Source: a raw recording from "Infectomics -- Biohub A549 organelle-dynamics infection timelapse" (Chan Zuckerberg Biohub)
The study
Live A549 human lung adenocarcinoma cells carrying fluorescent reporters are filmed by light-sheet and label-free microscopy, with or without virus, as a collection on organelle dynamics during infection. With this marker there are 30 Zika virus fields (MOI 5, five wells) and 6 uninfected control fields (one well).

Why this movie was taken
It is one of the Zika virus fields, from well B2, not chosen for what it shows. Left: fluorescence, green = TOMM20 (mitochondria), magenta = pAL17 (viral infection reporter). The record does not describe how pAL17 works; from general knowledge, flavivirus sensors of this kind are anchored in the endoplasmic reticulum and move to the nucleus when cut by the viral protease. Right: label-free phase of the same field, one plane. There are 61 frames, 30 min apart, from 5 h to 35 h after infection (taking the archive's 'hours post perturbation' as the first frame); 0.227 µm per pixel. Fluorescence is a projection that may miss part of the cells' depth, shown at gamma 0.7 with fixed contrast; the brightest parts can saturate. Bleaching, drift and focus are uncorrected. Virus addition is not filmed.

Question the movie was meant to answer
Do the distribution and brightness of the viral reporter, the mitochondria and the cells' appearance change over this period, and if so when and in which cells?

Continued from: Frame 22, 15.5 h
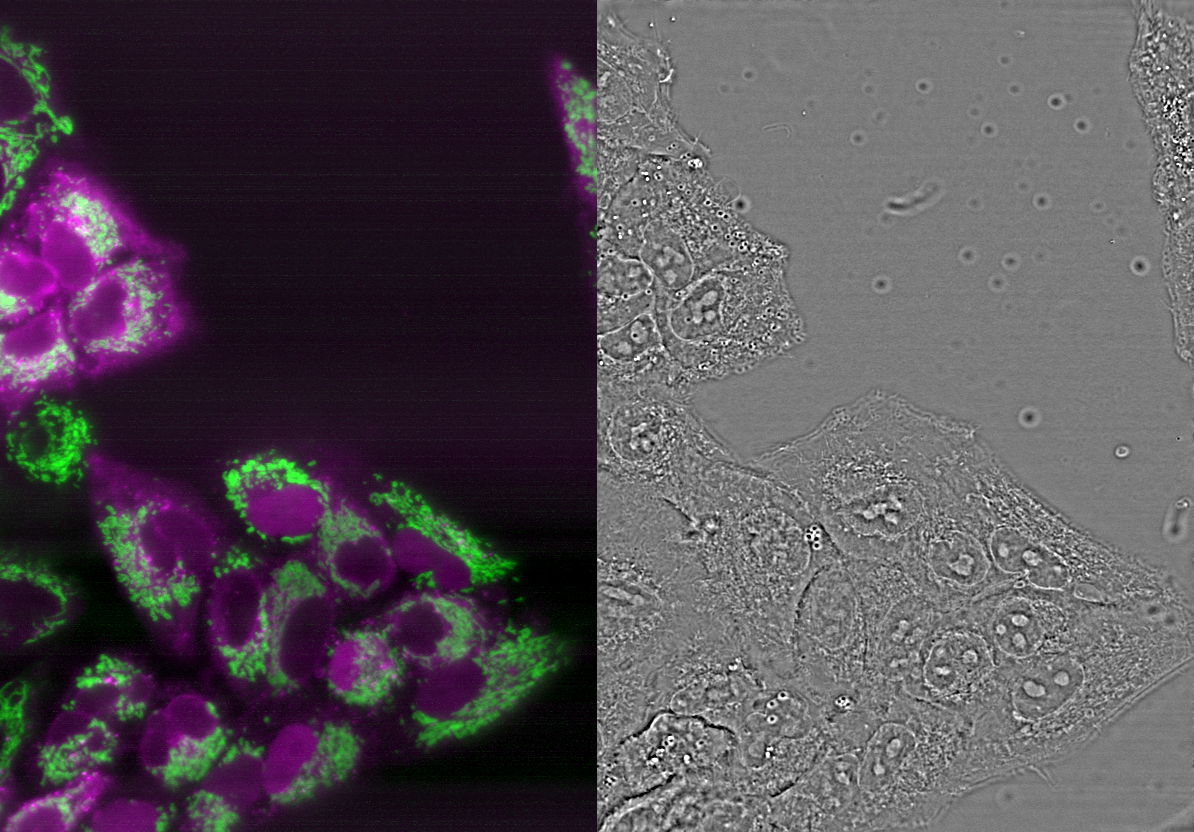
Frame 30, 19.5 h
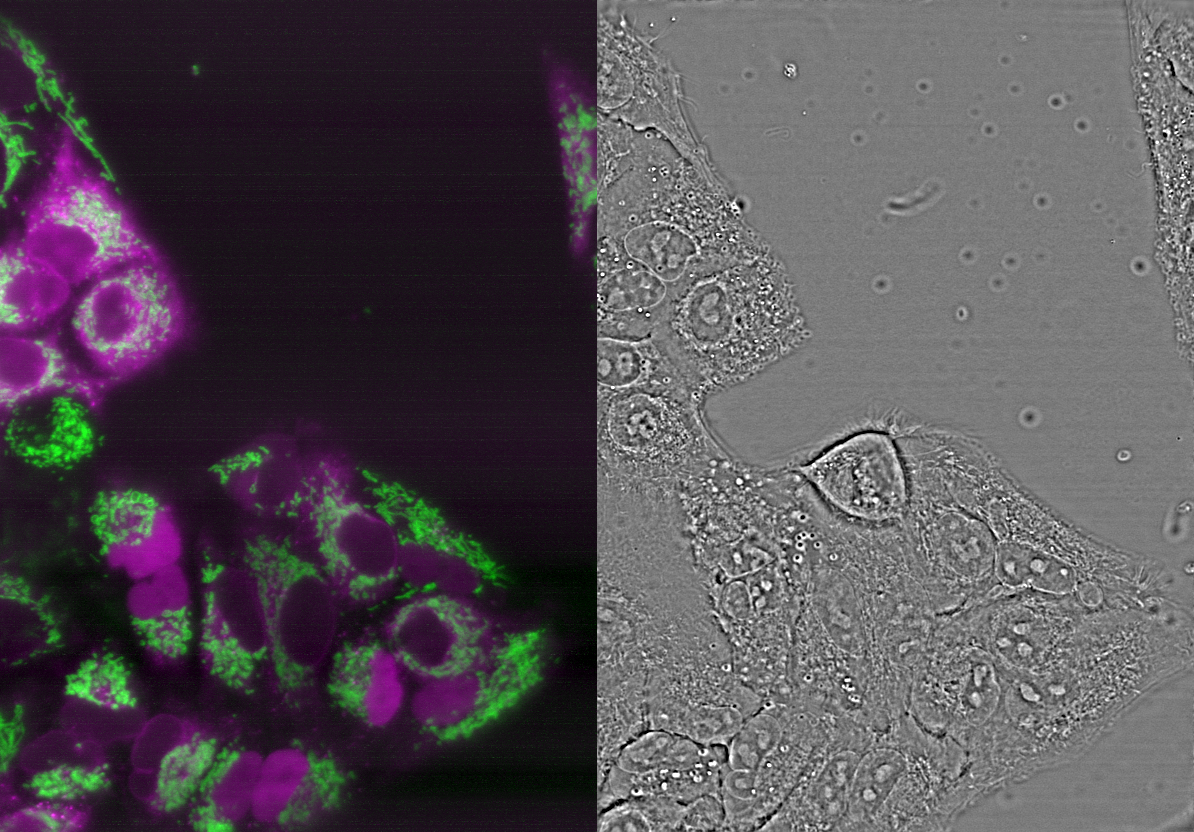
Zika protease activity now becomes the best explanation for several nuclei. The leftmost pAL17-positive cell rounds at 16.0 h and has become two daughters by 17.0 h. The upper daughter's nucleus starts brighter than the mother's ever was and gains about a third more by 19.5 h; the lower one starts dimmer and rises slowly. Little pAL17 remains in their cytoplasm. Mixing at mitosis could start this, but a continuing rise favours reporter cut from the ER and held in the nucleus.

Cells that do not divide support this. The right-centre nucleus, already well filled, brightens a little further and becomes indented, with mitochondria massed on the concave side. The lower-edge neighbour fills steadily beside a one-sided mitochondrial mass, and two more cells, at the lower edge and the island's right tip, reach well over one and a half times their 15.5 h level. In A549 cells, Zika replication vesicles cluster on one side of the nucleus at the microtubule-organising centre (PMC13288479), which could shape cells this way, though no viral structure is labelled here.

The topmost island cell contracts into a raised body with retraction fibres at 19.0–19.5 h. Its nuclear pAL17 disperses and coarse granules line up across the cell, so mitosis with envelope breakdown fits better than detachment. The two central nuclei stay dim and the upper cluster shows no comparable shift, so any infection is asynchronous.

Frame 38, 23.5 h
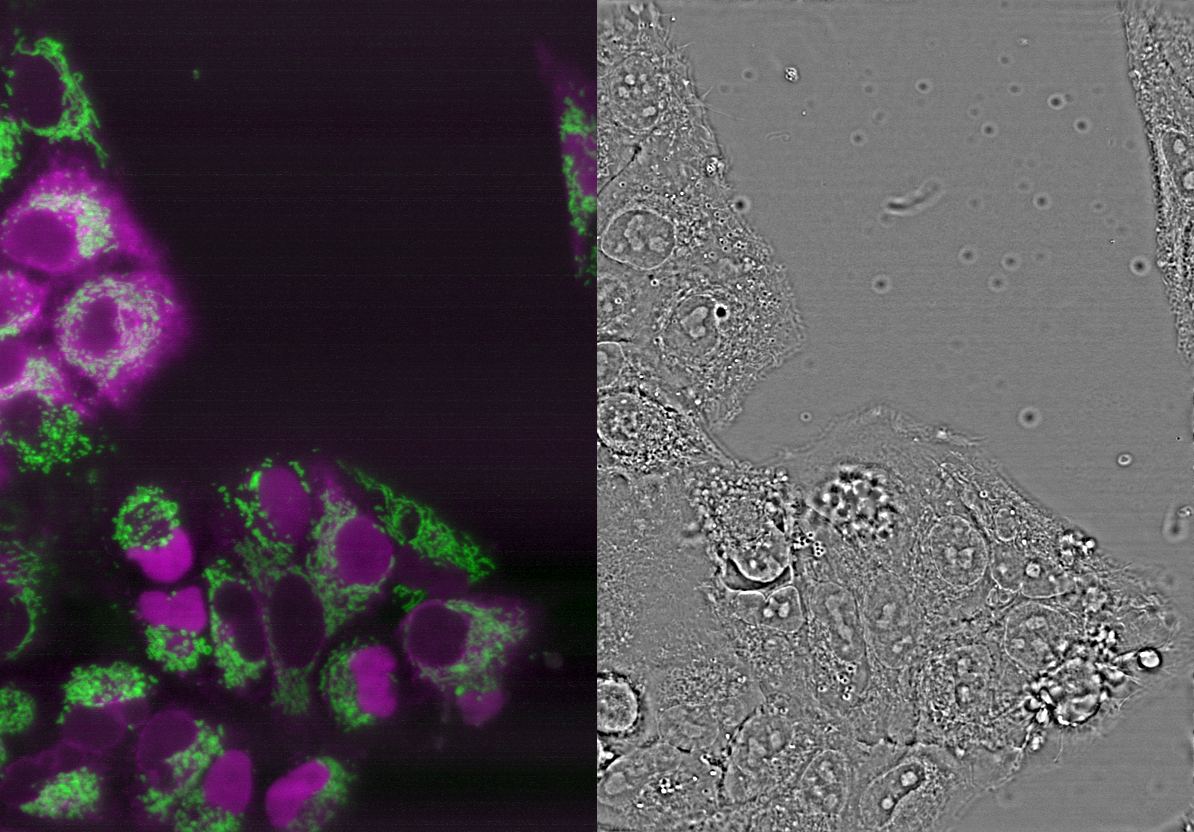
Nuclear pAL17 spreads to more island cells, strengthening the case for Zika protease activity, and cells begin to die. The non-dividing cell beside the topmost one gains nuclear signal progressively from about 21.5 h, roughly doubling by 23.5 h, so mitotic mixing cannot explain it. Two cells at the lower edge also keep filling, one of them undivided since the start of the film. The two daughters from 17.0 h keep intensely filled nuclei, which become dented and lobed facing a rounded zone ringed by short mitochondria. The right-centre nucleus looks similar. Virus-remodelled ER pressing on the nucleus is likely, though TOMM20 cannot show it.

The cell at the island's right tip, whose nucleus had filled gradually and levelled off by about 20.0 h, collapses between 23.0 and 23.5 h into a blebbing body; its mitochondrial crescent disappears and a small pAL17 remnant is left. Apoptosis probably explains this, perhaps triggered by infection. The topmost cell emerges from its rounding with two compartments at 20.5–22.5 h, both filled by the end; one then gives way to a blebbing mass while a filled nucleus remains beneath or beside it, so one daughter is probably dying.

Two central nuclei remain dim, and the upper cluster keeps abundant cytoplasmic pAL17, so the response remains asynchronous.

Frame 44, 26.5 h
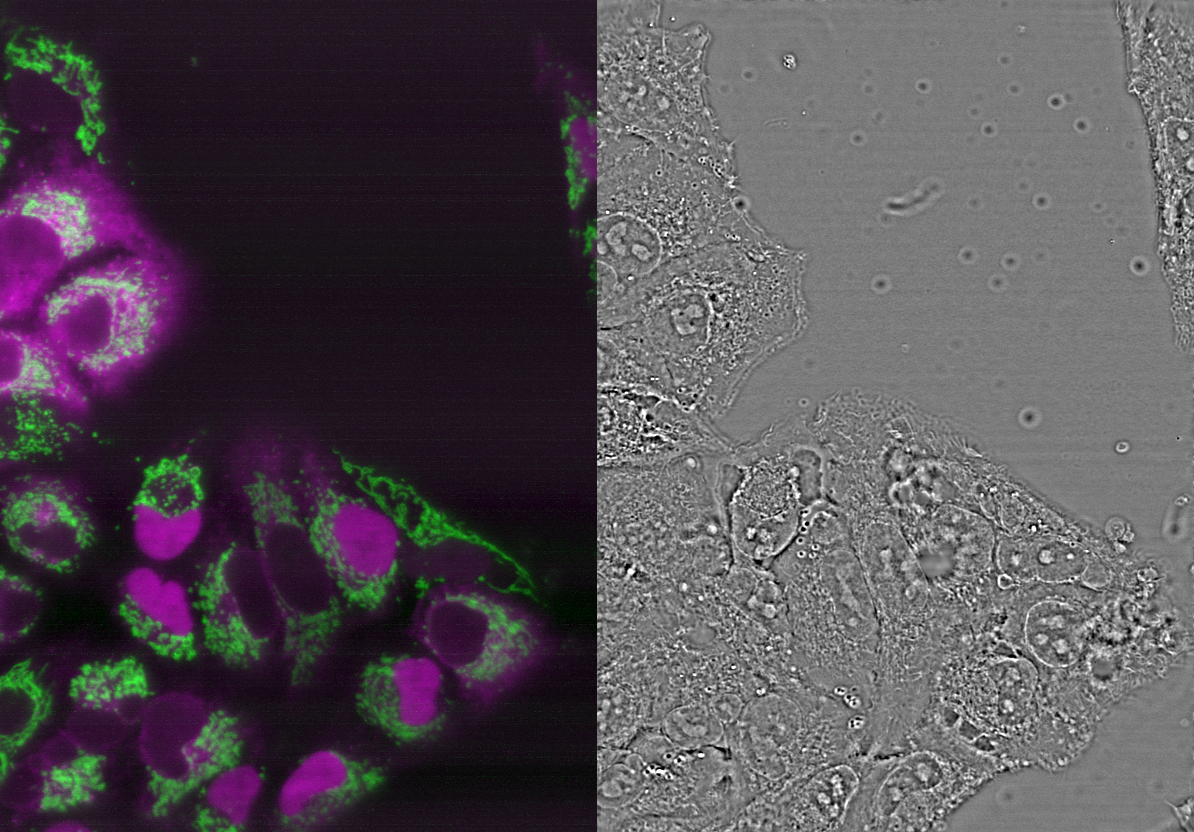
The reporter-positive cells are diverging in fate: another dies, while others hold or build up nuclear pAL17. The topmost cell's remaining filled nucleus and its mitochondria vanish between 23.5 and 24.0 h, leaving blebbed debris that compacts over its neighbours. So the nucleus noted at 23.5 h was not a lasting survivor. Virus-triggered apoptosis is likely, though detachment from the imaged depth could account for the abrupt loss. Adjacent cells then spread pAL17-bearing cytoplasm into the vacated edge.

The non-dividing neighbour's nucleus keeps brightening, supporting continuing reporter cleavage. The 17.0 h daughters stay alive with filled nuclei, one capped and one lobed against their mitochondrial shells; a sustained ER replication compartment would explain this, but it remains unlabelled.

At the left edge, a pAL17-poor cell rounds at 26.0 h and two cells with mitochondria around their nuclei lie there by 26.5 h, probably daughters. Two central nuclei stay dim and the upper cluster's reporter remains largely cytoplasmic.

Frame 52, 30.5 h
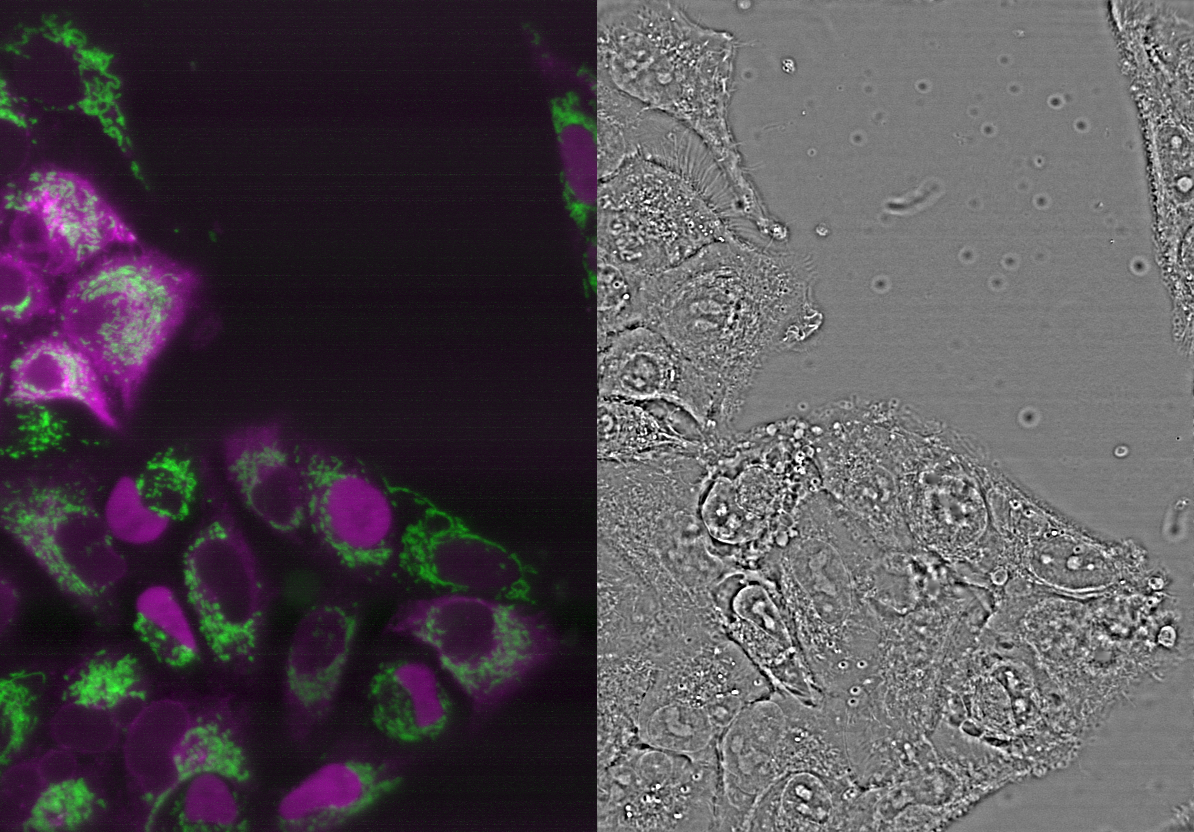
One of the two central dim-nucleus cells divides, giving a useful comparison for the infection reporter. It is still a single elongated cell at 29.0 h, rounds at 29.5 h with a chromosome plate visible across it in phase, and by 30.0 h has become two smaller cells with mitochondria ringing their nuclei. At 30.5 h both nuclei remain dim for pAL17, so division alone need not leave the strong filling seen in the 17.0 h daughters, which supports cleavage there, although this mother expressed little reporter.

Those 17.0 h daughters keep filled nuclei but look increasingly stressed. The upper one's TOMM20 shell shows small peripheral rings, clearest at 28.5–29.0 h, then shrinks as the nucleus shifts around it and its border blebs; the lower one narrows into a spindle. Virus-remodelled ER with mitochondrial swelling is plausible, and early death possible. Several filled nuclei now lose signal: the upper daughter's and the right-centre one fall by about a quarter to a third from 27.0 to 30.5 h, and the non-dividing neighbour's falls from its 29.0 h peak. The lower-edge nucleus holds steady, so fading of the whole field is not enough; turnover or less reporter being made could contribute.

The upper cluster is still dividing. Its lowest visible cell is round, without a visible nucleus, at 29.5 h and has one small nucleus by 30.0 h. Its uppermost cell contracts at 30.5 h, leaving fan-like retraction fibres, probably entering mitosis. The cluster's reporter remains largely cytoplasmic.

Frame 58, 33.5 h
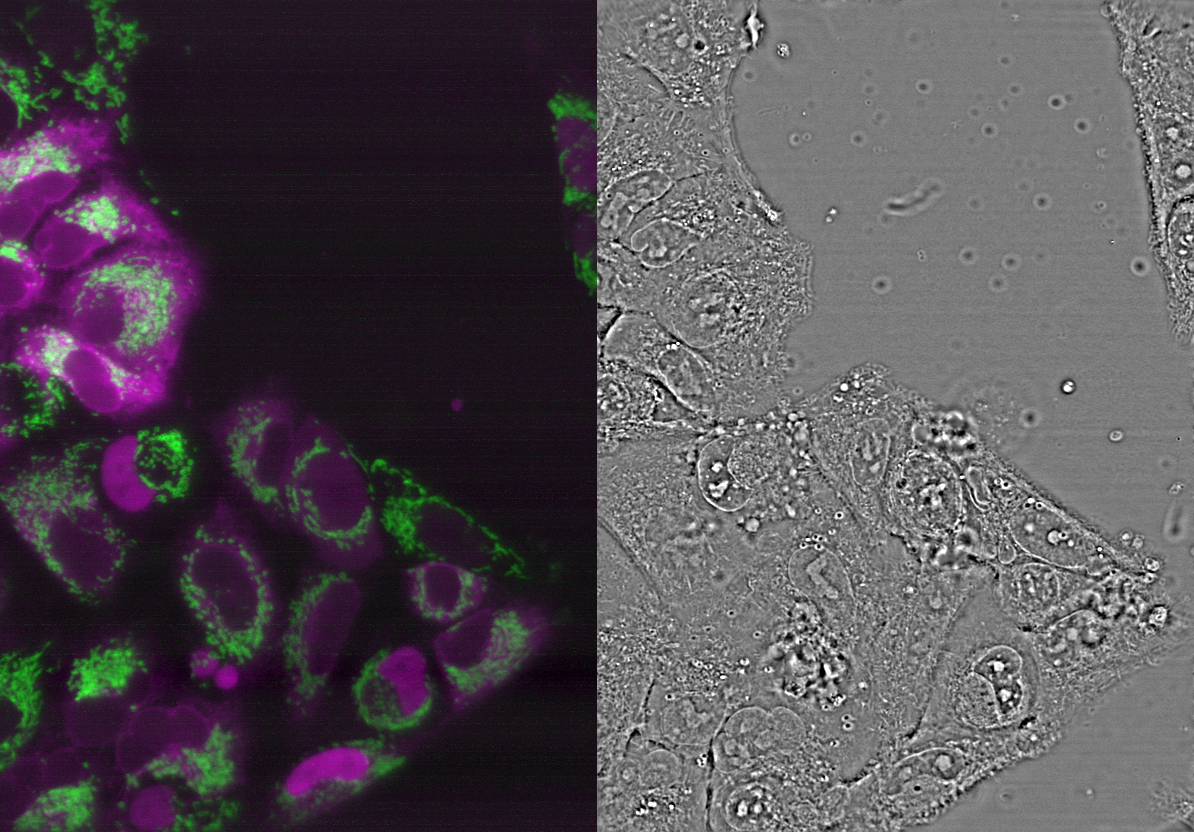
The infected-looking cells continue to diverge. The lower 17.0 h daughter stays a tight spindle with a filled nucleus until 33.0 h, then collapses by 33.5 h into a blebbing body with small pAL17 spheres and no recognisable TOMM20 network, probably apoptosis. Its sister persists, its nucleus still filled and capped beside a compact mitochondrial shell.

The non-dividing cell whose nucleus had been brightening until 29.0 h holds about 60% of that peak to 32.5 h, then drops to under a fifth of it by 33.5 h. Other filled nuclei hold steady across that hour, so focus or bleaching does not account for it. Its nuclear outline and mitochondria remain while faint pAL17 appears in the cytoplasm, suggesting leakage through a failing nuclear envelope; reporter degradation or approaching mitosis is possible. Nuclear pAL17 is therefore not a permanent record of cleavage.

A right-edge cell rounds by 32.0 h and forms two daughters by 32.5 h, whose nuclei stay only modestly labelled, again separating division from strong filling. In the upper cluster, the uppermost cell that contracted at 30.5 h has become two cells by 31.0 h, and their nuclei become smoothly filled as they spread. Reporter mixing at mitosis explains that without cleavage, and cytoplasmic pAL17 remains abundant there.

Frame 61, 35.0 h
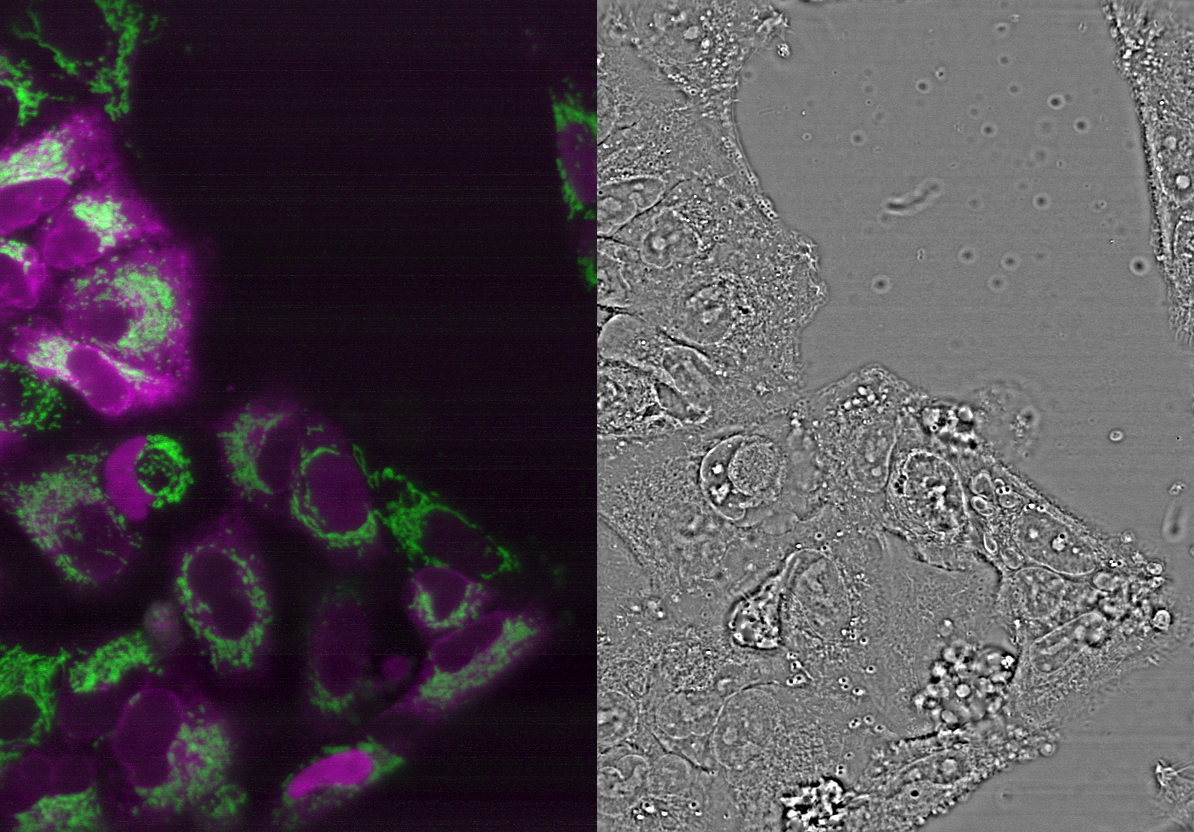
Death now spreads among the cells with filled nuclei, though not to all of them. The right-centre cell, whose nucleus was filled early and dented by 17–19 h, shrinks at 34.0 h with its pAL17 condensing, and by 34.5 h it is a blebbing body without a TOMM20 network. A lower-edge cell with a moderately filled nucleus likewise collapses between 34.0 and 34.5 h. Apoptosis after prolonged viral replication is likely, though no death marker confirms it. The cell beside the first death spreads as its TOMM20 signal dims, probably thinning out to cover the vacated space.

Its lower-edge neighbour, undivided since the start of the film, still has one of the most strongly filled nuclei in the island and looks intact at 35.0 h. Strong nuclear pAL17 therefore does not fix when a cell dies. The surviving 17.0 h daughter keeps its pAL17-filled crescent nucleus around a round, granular zone with ring-like mitochondria, consistent with remodelled ER and mitochondrial swelling. The cell whose nucleus faded at 33.5 h appears intact, undivided and still modestly labelled, weakening the envelope-failure and mitosis readings. The upper cluster still holds abundant cytoplasmic pAL17, so widespread cleavage there remains undemonstrated at 35 h.

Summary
Zika virus makes its proteins at the ER, where the viral protease would cut ER-anchored pAL17 and release it to the nucleus, as in a published sensor of this design (PMC9640912), if this one works alike. From 5 to about 12 h, these A549 cells mainly migrate and divide, with pAL17 largely cytoplasmic and mitochondria tubular; some nuclei are already smoothly filled, as in uninfected cells. From about 12 to 15 h, three undivided cells (topmost, right-centre and lower-edge) gain nuclear pAL17. The leftmost cell divides at 16–17 h and its daughters' nuclei keep brightening for hours; another undivided cell fills from about 21.5 h. Several filled nuclei become dented, with mitochondria packed beside them. In A549 cells, Zika replication vesicles cluster on one side of the nucleus (PMC13288479), which could explain this. Cells collapse into blebbing bodies from about 23 h, yet the lower-edge cell survives to 35 h. Apoptosis is likely but unmarked. Other cells keep dividing with dim nuclei, so infection is asynchronous.

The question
Largely yes, in individual island cells. pAL17 shifts from cytoplasm to nucleus from about 12–15 h, and most clearly between 15.5 and 26.5 h. Undivided cells are the strongest evidence, since mitotic mixing cannot explain them. Two partly overlapping uninfected fields of one well support this: their nuclei only fade, with none as bright after about 25 h as the several filled nuclei here, and blebbing bodies do not accumulate. A Zika field from another well shows filled, dented nuclei and many dying cells. Mitochondria change mainly in distribution, forming compact shells with some rings (26.5 and 35.0 h); TOMM20 also dims by about a third in the controls, so a brightness effect is not established. The bright upper cluster stays ambiguous. Without a viral stain, infection of each cell and its role in death remain inferred.

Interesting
1. At 35.0 h, the surviving 17 h daughter's pAL17-filled nucleus curves around a round, granular zone ringed by mitochondria. This could be a virus-remodelled ER compartment. The shape is clear, its identity moderately likely. Staining for double-stranded RNA and NS3, plus correlative electron microscopy, would test it.

2. One undivided cell's nuclear pAL17 peaks at 29 h, slips to about 60%, then falls to under a fifth of the peak between 32.5 and 33.5 h, yet the cell looks intact at 35.0 h. The reporter may be degraded or exported, or protease activity may have fallen. The loss is certain, the cause open. Proteasome or export inhibitors, with a second nuclear marker to expose leakage, could separate these.

3. Cytoplasmic pAL17 puncta fade in uninfected cells too, to about a third of their early number by 35 h, so bleaching or falling expression explains much of the loss. In the island, and in another Zika field, they fall to under a tenth. Cleavage or altered lysosomal turnover may add to the fading; I am unsure which. A lysosome marker and varied light exposure would tell.

